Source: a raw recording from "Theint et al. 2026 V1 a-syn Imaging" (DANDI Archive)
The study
The authors inject primary visual cortex (V1) of Thy1-jRGECO1a mice with alpha-synuclein pre-formed fibrils, which seed aggregates, or a control solution. They image the awake mice through a cranial window over the following months, to ask how cortical alpha-synuclein pathology affects spontaneous and visually evoked neuronal activity.

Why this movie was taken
It is one of many recordings, not chosen for what it shows, and may be uneventful. Mouse 123, awake and head-fixed, 7 months after injection; the file does not say which injection. Two-photon imaging, upper layers of V1, 111 µm deep. Left: jRGECO1a fluorescence, which brightens when neurons and their processes fire; it does not report aggregates. Right: same field, dF/F against each pixel's 30th percentile in the clip, black 0% to white +60%; faint flickering grain is photon noise. By protocol, gratings drifting in one of 8 directions were shown to the opposite eye for 1 s, with 3 s of gray between; onsets and directions are not in the file. Excerpt of 59.6 s, 150 frames, each averaging 4 raw frames (10 Hz), so 0.4 s apart. Pixels 1.1 µm. Aligned in plane and smoothed; motion in depth and bleaching uncorrected. The picture may be rotated or mirrored.

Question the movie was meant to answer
Which structures, if any, change in fluorescence during grating viewing, when and where?

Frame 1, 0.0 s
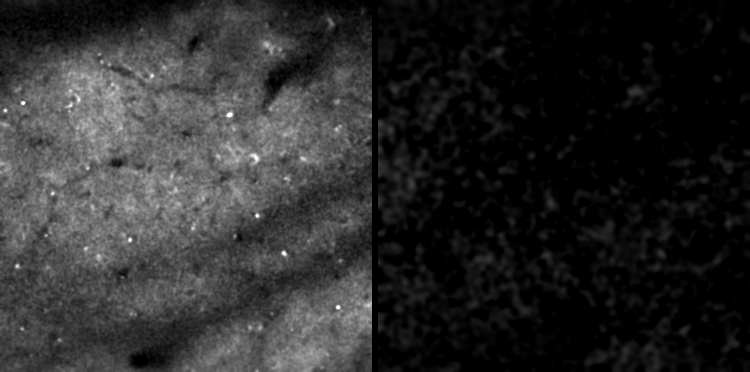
The tissue is a living patch of upper visual cortex about half a millimetre across, at a depth where layer 1 gives way to layer 2/3. Thy1 drives jRGECO1a mainly in excitatory pyramidal neurons, so the even glow is probably neuropil: a mesh of dendrites, including apical tufts of deeper cells, and axons too fine to resolve. Blood vessels carry no indicator and show as dark branches and broad shadows. The compact bright specks may be indicator held in lysosomes, as reported for jRGECO1a in other work (PMC4846379, PMC6181368); they cannot be read as alpha-synuclein aggregates. Few cell bodies stand out.

When neurons spike, calcium enters through voltage-gated channels and binds jRGECO1a, which brightens within tens of milliseconds. In Thy1-jRGECO1a lines the signal halves within about 0.11-0.18 s once firing stops (PMC6181368), so most of a transient can vanish between two frames here. Drifting gratings should drive neurons tuned to that direction, in mouse V1 typically scattered among differently tuned neighbours, while arousal or running can lift the whole neuropil. The experiment asks whether seeded pathology alters this activity.

At this moment the network is near its resting level: dF/F holds only faint grain, with one weak patch beside the dark branching vessel. That patch could be slight neuropil activity or tissue shift at the vessel edge, and a single frame cannot separate them.

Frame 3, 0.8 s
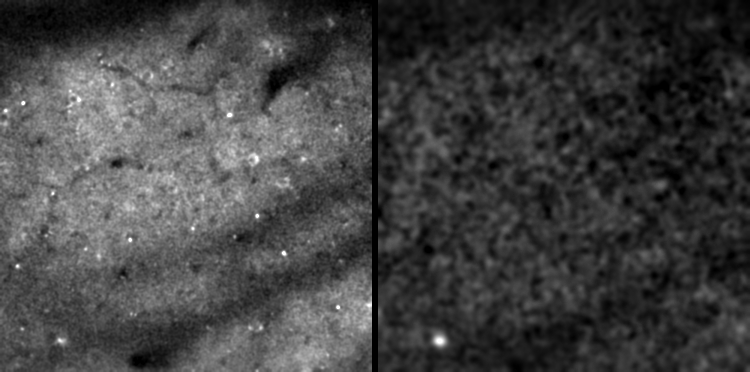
A broad stretch of neuropil brightens together between 0.4 and 0.8 s, probably because many dendrites and axons took up calcium at once. The rise is modest, roughly 10% dF/F, and weakest around the dark branching vessel, at about 6%. Shared synaptic drive, from a grating or a change in arousal, would explain this diffuse pattern, but the onset times are unknown. Neuropil fluctuations in mouse V1 are known to be coherent over hundreds of micrometres (PMC5519560).

Two structures respond separately, before the neuropil. A compact one about 10 µm across, in the vessel-shadowed tissue, lights up by 0.4 s and is brighter still at 0.8 s, probably a small cell body or a thick dendrite cut across. Across the field, beside the vessel shadow, a soma's cytoplasmic ring appears at 0.4 s and is weaker at 0.8 s. Both start while their surroundings are quiet, which favours spiking in these cells over tissue movement, and their shared onset would fit a grating, though one event cannot show it.

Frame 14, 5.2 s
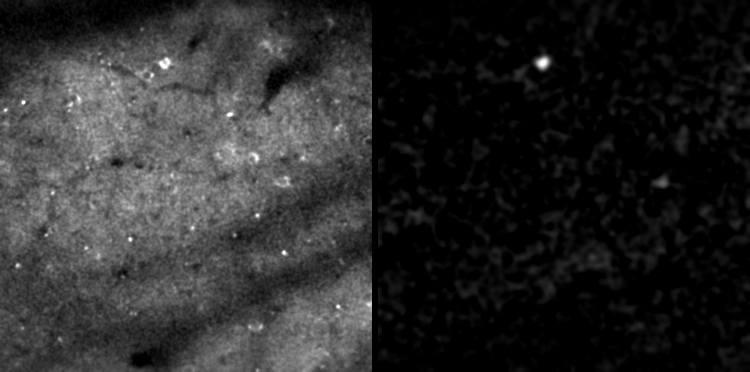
The patch moves from shared neuropil activity to firing by individual neurons, ending in a joint response of scattered cells. The neuropil stays raised at 1.6 s, then dims gradually and drops to baseline at 5.2 s. That is much slower than jRGECO1a's own decay, so synaptic input probably tapered off.

Meanwhile scattered cell bodies take turns. A mid-field neuron with a short process, probably a dendrite, lights up at 1.6 s and fades over the next second or two. A neuron beside a thin vessel brightens weakly at 3.2 s, strongly at 3.6 s, is nearly quiet at 4.4 s and bright again at 5.2 s, suggesting separate spike bursts. At 4.0-4.4 s a neuron near the dark branching vessel and a cell at the field edge light, and at 4.8 s the soma beside the vessel shadow becomes the brightest in the field, then loses most of its signal by 5.2 s. Many are rings because the indicator fills cytoplasm and spares the nucleus, so more somata lie in this plane than first noted.

The shadow soma last fired at 0.4 s, about one grating cycle earlier, so the 4.0-4.8 s group may be answering a grating. The thin-vessel neuron's bursts, 1.6 s apart, do not fit one response per cycle and are more likely spontaneous.

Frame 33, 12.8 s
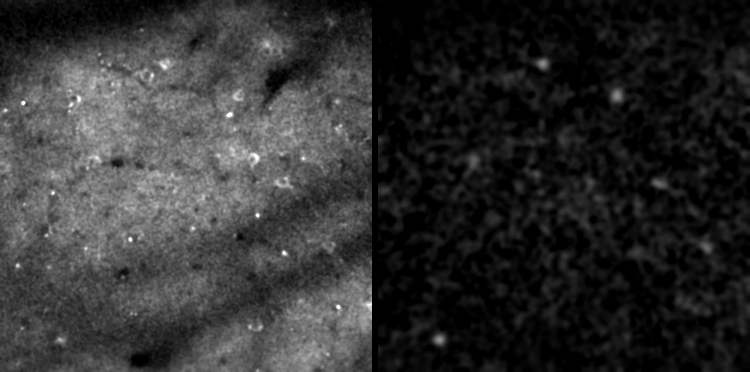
Firing gathers into joint responses about 4 s apart, separated by quieter spells. The thin-vessel neuron fires a further burst at 5.6-6.0 s, nearly gone by 6.4 s, and the neuropil swings down twice, at 6.4 and 7.2 s, with few cells active.

From 8.0 to 9.2 s several scattered somata light in overlap: first the neuron near the dark branching vessel, strongest at 8.0-8.4 s, then the soma beside the vessel shadow and the compact cell in the vessel-shadowed tissue at 8.8-9.2 s. All are nearly quiet by 10.0 s. The branching-vessel neuron returns from 10.4 s in separate bursts. The shadow soma is bright again at 11.2-11.6 s, when two mid-field cells join it, and the compact cell fires at 12.4-12.8 s.

These cells were last active around 4.0-4.8 s, so the group has now fired near 4, 8 and 12 s, as responses to successive gratings would. The compact cell is the clearest, at 8.8-9.2 and 12.4-12.8 s. The brief delays between cells could reflect tuning or response to different parts of the drifting pattern. The thin-vessel neuron, active again from 11.2 s, does not share the schedule. At 10.4 s a faint elongated streak, possibly a dendrite, appears once. The neuropil rises by about 6% at 11.2 s, so no broad wave as large as the first recurs.

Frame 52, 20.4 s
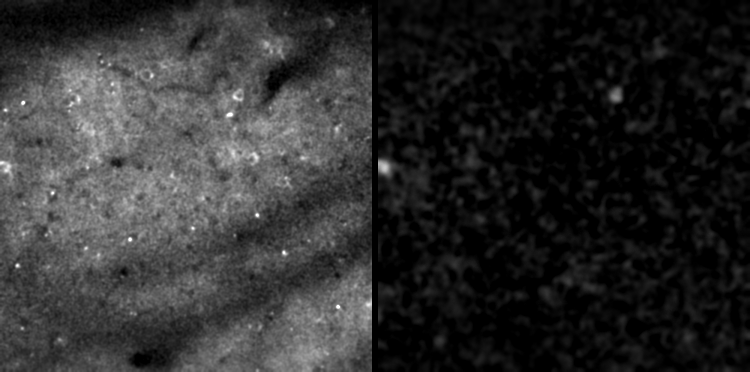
Firing passes to the thin-vessel neuron, then runs down through two brief lulls before a few scattered neurons restart. The thin-vessel neuron is the strongest cell at 13.2-13.6 s, fires hard again at 15.6 s and weakly at 17.6 s, so it keeps bursting on its own while most others are quiet. The neuron near the dark branching vessel fires at 12.8-13.2 s and again at 14.0 s as the neuropil rises by about 6%; by 15.2 s both have subsided.

At 16.0-16.8 s and again at 18.0-18.4 s the whole field sits about 6% below baseline, recovering between. Fixed bright specks keep their brightness, so these dips are probably falls in shared synaptic input rather than lost light or focus.

Three somata light at 19.2 s, one beside the vessel shadow that was also weakly active at 12.8 s. They fade by 20.4 s, as a cell at the field edge, rising since 20.0 s, fires strongly and the branching-vessel neuron returns. The compact cell lit at 12.4-12.8 s reappears weakly at 16.8 s and begins again at 20.4 s, keeping the 4 s spacing seen since 8 s. With little response from the rest of the group near 16 s, this would fit gratings whose direction did not suit those cells.

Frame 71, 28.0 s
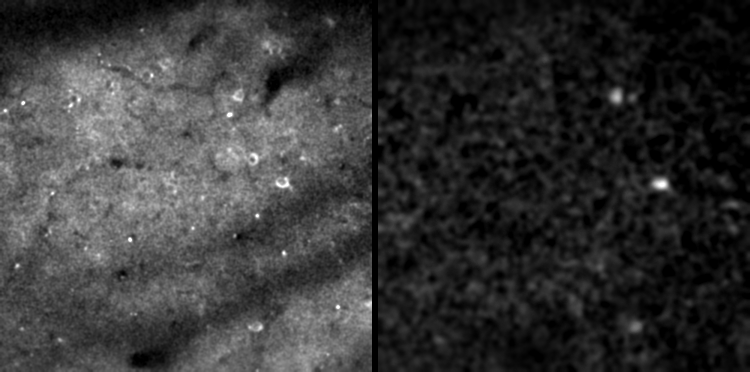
A group of neurons answers together near 20.8 s, then sparse firing passes between changing cells under one sustained neuropil rise. At 20.8 s the soma beside the vessel shadow, the compact cell in the vessel-shadowed tissue and the branching-vessel neuron are all lit, just after the edge cell's response at 20.4 s. These are the cells that fired near 8 s, three grating cycles before, so visual drive is now the likelier explanation. By 21.6 s the branching-vessel and edge cells are quiet and several other somata light. The thin-vessel neuron is active on and off from 21.6 to 25.2 s, in separate bursts.

The neuropil jumps briefly at 22.4 s, then stays 8-10% up from 23.6 to 24.8 s, nearly as high as the opening wave, so shared synaptic input probably rose for over a second. The edge cell fires during it, from 24.0 to 25.2 s, one cycle after its last response; by 25.6 s almost all are quiet.

A mid-field soma fires alone at 27.2 s. The shadow soma then lights strongly at 27.6-28.0 s and the branching-vessel neuron at 28.0 s, two cycles after their last response. A ring-shaped cell beyond the large vessel glows faintly from 25.2 s, too weakly to separate firing from slight depth drift.

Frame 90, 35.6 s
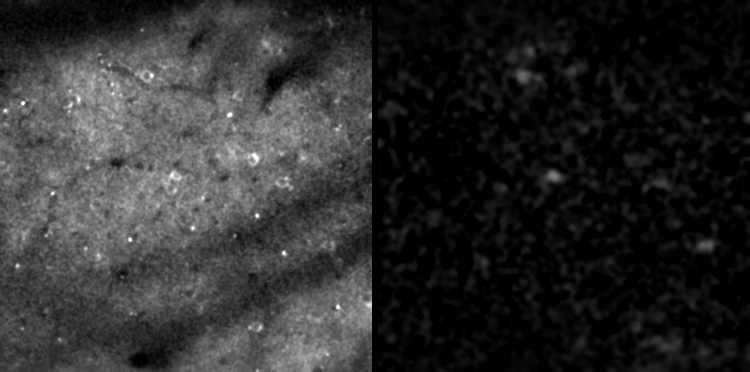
Two joint responses a grating cycle apart frame a burst from the thin-vessel pair, and a field-wide dip follows. The soma beside the vessel shadow and the compact cell are lit together at 28.8 s. At 29.2 s a mid-field soma and an edge cell light up as the shadow soma fades; at 29.6 s a second mid-field soma lights with a long thin process, probably a dendrite. At 30.4 s two neighbours by the thin vessel respond together while the neuropil rises by about 10% for one frame, and the more active one then fires alone, strongest at 31.2 s. The ring-shaped cell beyond the large vessel is lit at 30.4-30.8 s and is nearly quiet by 32.0 s, which favours real calcium activity over drift.

From 32.0 to 32.8 s the branching-vessel neuron, the edge cell seen at 20.4 and 24.0 s, the compact cell and the shadow soma all fire. Several of these were active at 28.0-28.8 s, so the 4 s spacing is kept and visual drive is well supported.

At 33.2 s nearly the whole field falls about 10% below baseline, recovering by 34.0 s. The drop is uniform, but fixed bright specks do not dim with it and the indicator clears fast enough, so a brief loss of shared input is likelier than lost focus. The mid-field soma is active again at 34.4 s and its close neighbour at 35.6 s, joined by a spot in the vessel-shadowed tissue.

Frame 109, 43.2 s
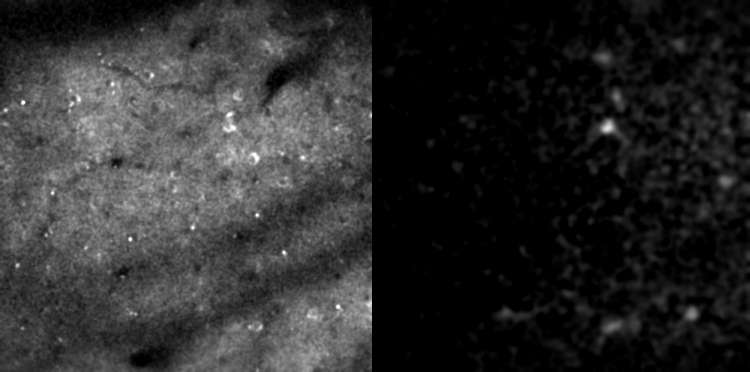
The patch gives two joint responses one grating cycle apart, with a separate neuropil surge between them. At 36.0-36.4 s the edge cell and the soma beside the vessel shadow fire strongly as the neuropil jumps about 8%. Firing then thins to two somata at 36.8-37.2 s and almost none at 38.0 s.

A different set leads the surge: one of the thin-vessel pair and a small edge cell light at 38.4 s, the neuropil rises 6-8% at 38.8-39.2 s, and at 39.2 s a second edge cell and a mid-field soma become the strongest, the soma with a short process, probably a dendrite. By 39.6 s the neuropil has fallen back. At 40.0-40.8 s it rises again as the branching-vessel neuron, the shadow soma, the first edge cell and a cell near a dark mid-field vessel fire together, the fullest response of this group so far. The neuropil subsides by 40.8 s while these cells are still lit.

The group's 36 and 40 s responses keep the 4 s spacing of earlier ones, whereas the surges at 24, 30.4 and 39 s do not, so gratings probably drive the first and arousal or recurrent activity the second.

The field falls below baseline at 42.0 s. At 42.8-43.2 s the half containing the dark branching vessel is raised while the other stays low, with a soma below that vessel brightest; regional activity or tissue tilt could explain this one-sided return.

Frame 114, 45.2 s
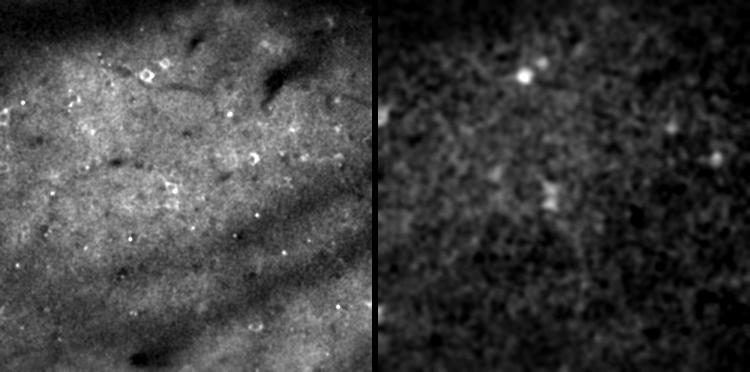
The patch passes from a brief lull into another shared surge. The soma below the branching vessel, a different cell from the branching-vessel neuron about 37 µm away, fades by more than half from 43.2 to 43.6 s and is quiet by 44.0 s, in keeping with calcium clearance after firing stops; almost no soma is active then. The edge cell that fired at 36 and 40 s responds again at 44.4 s, keeping the 4 s spacing, this time with little from the rest of its group, as a less favoured grating direction might give.

A mid-field soma is weakly lit at 44.4 s, and one of the thin-vessel pair begins to brighten at 44.8 s. By 45.2 s that neuron is strongly lit, its neighbour has joined, a second mid-field soma and the edge cell active at 39.2 s are lit, and the neuropil has risen by about 9%, most clearly on the thin-vessel side.

Several surge cells also took part at 39.2 s, so they may share input that arousal or recurrent activity can switch on. The thin-vessel pair fired with the neuropil rise at 30.4 s too, though the neuron that is brighter now is the one usually quieter. The side that stayed dark at 43.2 s is now the more active one, so that imbalance was transient, and the distinct cytoplasmic rings favour real firing in these cells.

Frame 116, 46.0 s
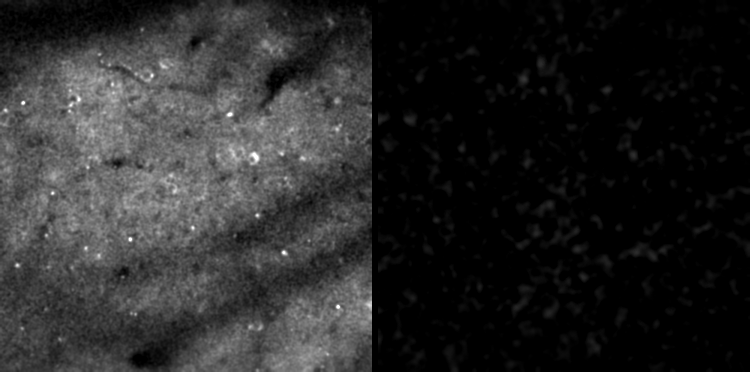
The shared surge ends abruptly, probably because firing stops and calcium clears quickly. By 45.6 s the neuropil and edge cell have dimmed and one of the two mid-field somata has faded, while the other stays lit with a short process, probably a dendrite. The brighter thin-vessel neuron is dimmer but still strong beside its neighbour.

By 46.0 s nearly the whole field is slightly below baseline and both thin-vessel rings have sunk to their resting appearance, a dark nucleus with a bright speck beside it. In Thy1-jRGECO1a lines the signal halves in 0.11-0.18 s (PMC6181368), so a loss this complete within 0.4 s is possible by clearance alone once spiking ends. A pale disc beside a mid-field soma re-emerges, so the plane may also have moved slightly, but fixed bright specks keep their brightness, which argues against lost focus as the main cause. The dip at 33.2 s looked the same in this respect.

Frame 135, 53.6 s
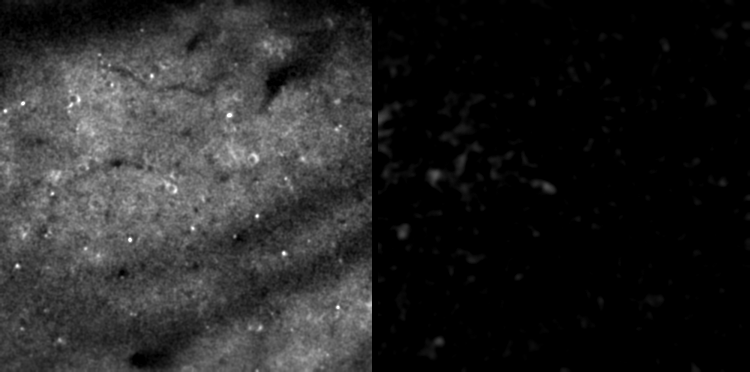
The patch recovers from the dip, then returns to sparse firing with weak joint responses on the 4 s schedule and two further dips. By 46.8-47.2 s the neuropil is up by 5-8% while a soma near the dark branching vessel and the ring-shaped cell beyond the large vessel fire.

The neuropil subsides by 47.6 s. The soma beside the vessel shadow and the compact cell in the vessel-shadowed tissue fire at 48.4-48.8 s. At 50.0 s the edge cell active in the 39 and 45 s surges gives the strongest response of this stretch as the neuropil rises about 5%, followed by a field-wide dip at 50.4 s. At 52.0-52.4 s the compact cell is bright again and the branching-vessel neuron lights, one cycle after the 48 s response. That neuron lies about 20 µm from the soma lit at 47.2 s; it is the same cell that fired at 8.4, 20.4, 28.0, 32.0 and 40.4 s, so its grating timing stands.

By 53.6 s most of the field is about 5% below baseline; a mid-field soma and a few cells near the opposite edge remain weakly lit. Thin vessels and a pale disc show more clearly, so the plane may have shifted slightly, but bright specks do not dim with the field and low shared activity probably explains most of the fall.

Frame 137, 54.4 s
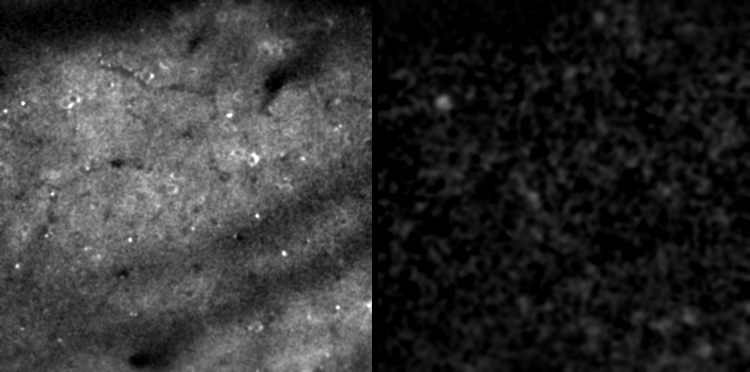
The patch returns to resting level within one frame. By 54.0 s faint grain is back over most of the field, slightly stronger on the side that had stayed active at 53.6 s, and by 54.4 s it is nearly even. Background synaptic activity probably resumed. A small shift of the plane could contribute, since a mid-field vessel changes in sharpness, but the fixed bright specks were no dimmer during the dip, so it is not needed to explain the recovery.

The few somata weakly lit at 53.6 s mostly fade. Loss within 0.4 s is compatible with calcium clearance in this indicator line.

At 54.4 s one soma-sized spot lights clearly, with no comparable neuropil rise. It is a small second ring pressed against a soma outlined by persistent specks beyond one end of a thin vessel, and was faintly visible at 53.2 s. A local burst of spikes in this neighbour would explain it; a small movement in depth that brings it into the plane remains possible.

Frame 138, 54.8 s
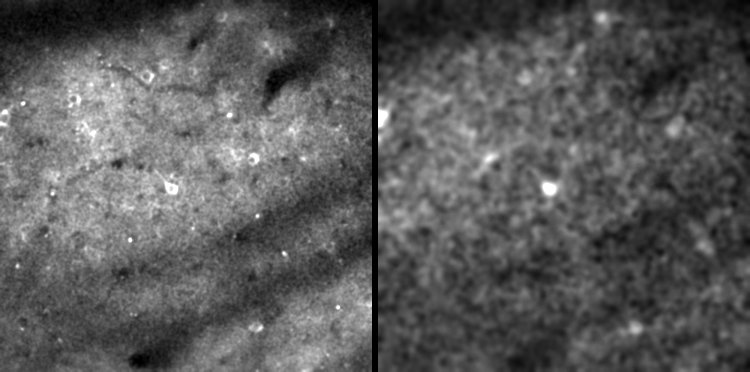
The patch breaks into its largest shared surge so far: within 0.4 s the neuropil jumps by about 20% dF/F, roughly twice any earlier rise, most on the thin-vessel side (27%) and least near the branching vessel and beyond the large vessel (17-18%). A mid-field soma and an edge cell light strongly. A short process, probably a dendrite, brightens with the mid-field soma, which fits a burst of spikes loading calcium into that cell. A short streak nearby may be another dendrite. The same mid-field soma and edge cell fired in the surges at 39.2 and 45.2 s, so this is probably a recurring group sharing input. Those surges are not spaced by 4 s, which makes arousal or running a likelier trigger than a grating.

A change of focus does not explain the rise, because the fixed bright specks do not brighten with it. Another mid-field ring stays crisp with almost no extra dF/F, as a cell not recruited would.

The small ring lit at 54.4 s no longer stands out from its brightened surroundings, and the speckled soma beside it has not yet fired strongly.

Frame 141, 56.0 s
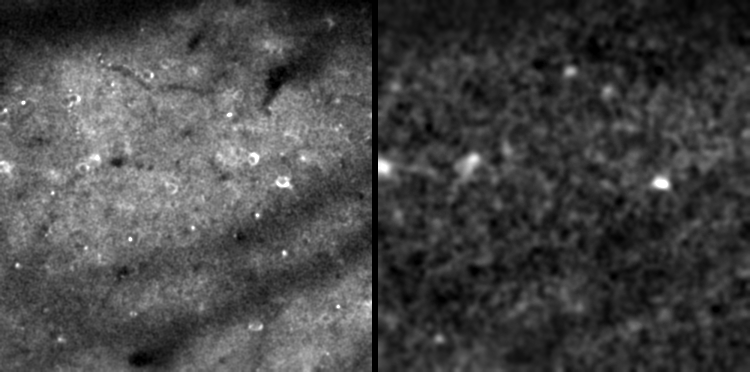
The surge recruits more neurons and holds for over a second, then gives way to a different, smaller active set. At 55.2 s the mid-field soma is still lit, while about six others brighten, including one of the thin-vessel pair, the soma outlined by specks, one beside the dark branching vessel and the ring-shaped cell beyond the large vessel. The mid-field soma, the edge cell and this thin-vessel neuron were also active around 45 s, which suggests recurring recruitment through shared input. The gap of about 10 s does not match the 4 s grating cycle.

By 55.6 s the thin-vessel neuron and mid-field soma are fading, while the neuropil stays near its peak. At 56.0 s the neuropil has fallen by about half but is still some 12% up, as high as the opening wave. The surge cells are now dim, and the soma beside the vessel shadow, the first edge cell and a cell near a dark mid-field vessel, with a probable dendrite, light strongly. These three fired together at 40.4 s, and the first two also at 36.0 s, so their response here probably follows a grating that happened to arrive as the surge ended.

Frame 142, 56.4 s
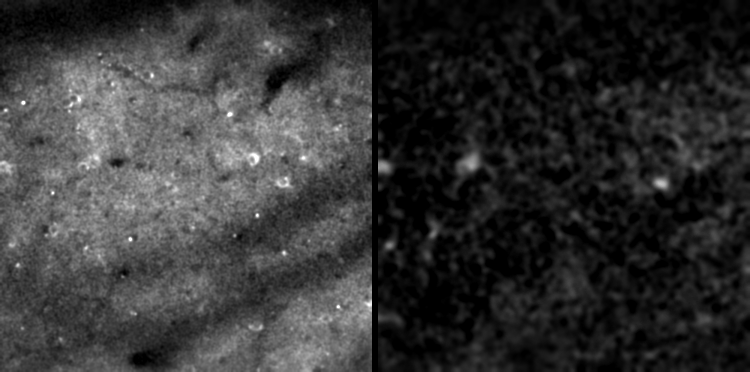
The surge drains away while the grating-timed cells wind down more slowly. The neuropil falls from about 12% to 5% above baseline: it is close to rest on most of the field and still raised by about 9% on the branching-vessel side, the side that was also slow to dim at 43.2 s.

The edge cell, the soma beside the vessel shadow and the cell with a probable dendrite all dim by 56.4 s but stay lit, each keeping more than half of its signal. After firing stops, jRGECO1a in Thy1 lines should lose most of its signal in 0.4 s (PMC6181368), so these cells probably went on firing at a lower rate into this frame. A thin streak beside the edge cell, possibly its dendrite, is lost.

The thin-vessel neuron has returned to its resting look of a dark nucleus and a speck. Two weak new dF/F spots appear on the opposite side of the field at emerging structures; a slight shift in the plane could produce these, so they are not secure evidence of firing.

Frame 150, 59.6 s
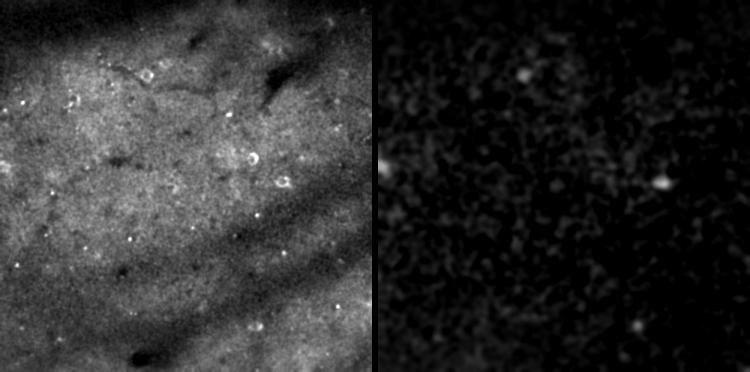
The patch sinks into a quiet spell, broken by one local pair of neurons, then a few cells restart. By 56.8 s the edge cell and the soma beside the vessel shadow have gone dark and most of the field is below baseline. It stays 1-5% low through 59.2 s, as expected if shared synaptic drive has fallen after the large surge.

At 58.0 s both thin-vessel neighbours brighten, their cytoplasmic rings plain. The usually quieter one then fades while the other climbs to a peak at 58.8 s and declines by 59.2 s, a course that fits separate spike bursts followed by calcium clearance. The pair also fired together at 30.4 and 45.2 s, but the more active one has burst alone many times, so shared input is only one possibility.

At 59.6 s the quieter thin-vessel neuron revives weakly, while the edge cell and vessel-shadow soma light again together, 3.6 s after their strong response at 56.0 s. This is one more step in the roughly 4 s series these two cells have followed through the clip, with some cycles missed, and it fits a response to the next grating.

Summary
In this patch of upper V1, excitatory neurons fire in small, changing groups while the surrounding neuropil, a mesh of dendrites and axons, carries shared input. Calcium entering during spikes brightens jRGECO1a, seen as cytoplasmic rings in active somata. Two kinds of activity overlap. About five scattered cells respond together roughly every 4 s, near 4, 8, 12, 20, 28, 32, 36, 40, 52 and 56 s, with weak or partial responses near 16, 24, 44 and 48 s. Separately, the neuropil rises about 10% at 0.8, 23.6-24.8, 30.4 and 45.2 s and 6-8% at 36.0, 38.8-39.2, 40.0 and 47.2 s, and jumps about 20% at 54.8-55.6 s, the largest surge by a factor of two, recruiting many somata. Other neurons, such as one beside the thin vessel, burst irregularly. Brief field-wide dips of 3-10%, as at 33.2, 42.0, 46.0 and 50.4 s, leave fixed bright specks undimmed, so they are probably lulls in shared input, though slight depth shifts may add. In Thy1 lines the indicator halves in 0.11-0.18 s (PMC6181368), so abrupt losses need no movement. The clip ends in a lull, with a few cells restarting at 59.6 s.

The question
The movie answers this largely. A small set of structures changes at the grating interval: a soma beside the vessel shadow, a neuron by the dark branching vessel, an edge cell, a compact cell in the vessel-shadowed tissue, and a cell with a probable dendrite near a dark mid-field vessel. Their activity peaks at a period of 4.0 s and holds the same phase within about half a second throughout the minute. The same analysis finds 4.0 s locking in three other recordings made during gratings and not in two made before a black screen, so the gratings are the likely cause.

The neuropil surges and many other somata do not follow the 4 s cycle and are better explained by arousal, running or recurrent activity. Onsets and directions are missing, so latency and tuning cannot be measured. With one mouse and unknown injection, the movie says nothing about alpha-synuclein's effect.

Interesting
The locked group responds strongly on some cycles and weakly on others, and its pattern is most alike 32 s apart, the length of eight directions at 4 s each. The directions may come in a fixed order, with cells preferring some of them. Confidence is low to moderate: fewer than two 32 s rounds are seen. The stimulus log would test it.

A mid-field soma and an edge cell fired together in the surges near 39, 45 and 55 s, more than shifted-time comparisons predict. They may belong to a group recruited by arousal rather than by gratings. Confidence is moderate in the pairing, low in the cause. Pupil and running records, or holographic stimulation, would test it.

Two neighbouring thin-vessel neurons fired together at 30.4, 45.2 and 58.0 s, but over the whole clip their correlation is no higher than shifted copies often give, so shared input is unproven.

One mid-field soma kept a ring about twice as bright as its surroundings throughout, with little dF/F. It may express more indicator, hold raised calcium or be unhealthy. Confidence in the appearance is high, in any cause low. A calcium-independent marker and later phospho-alpha-synuclein staining would separate these.

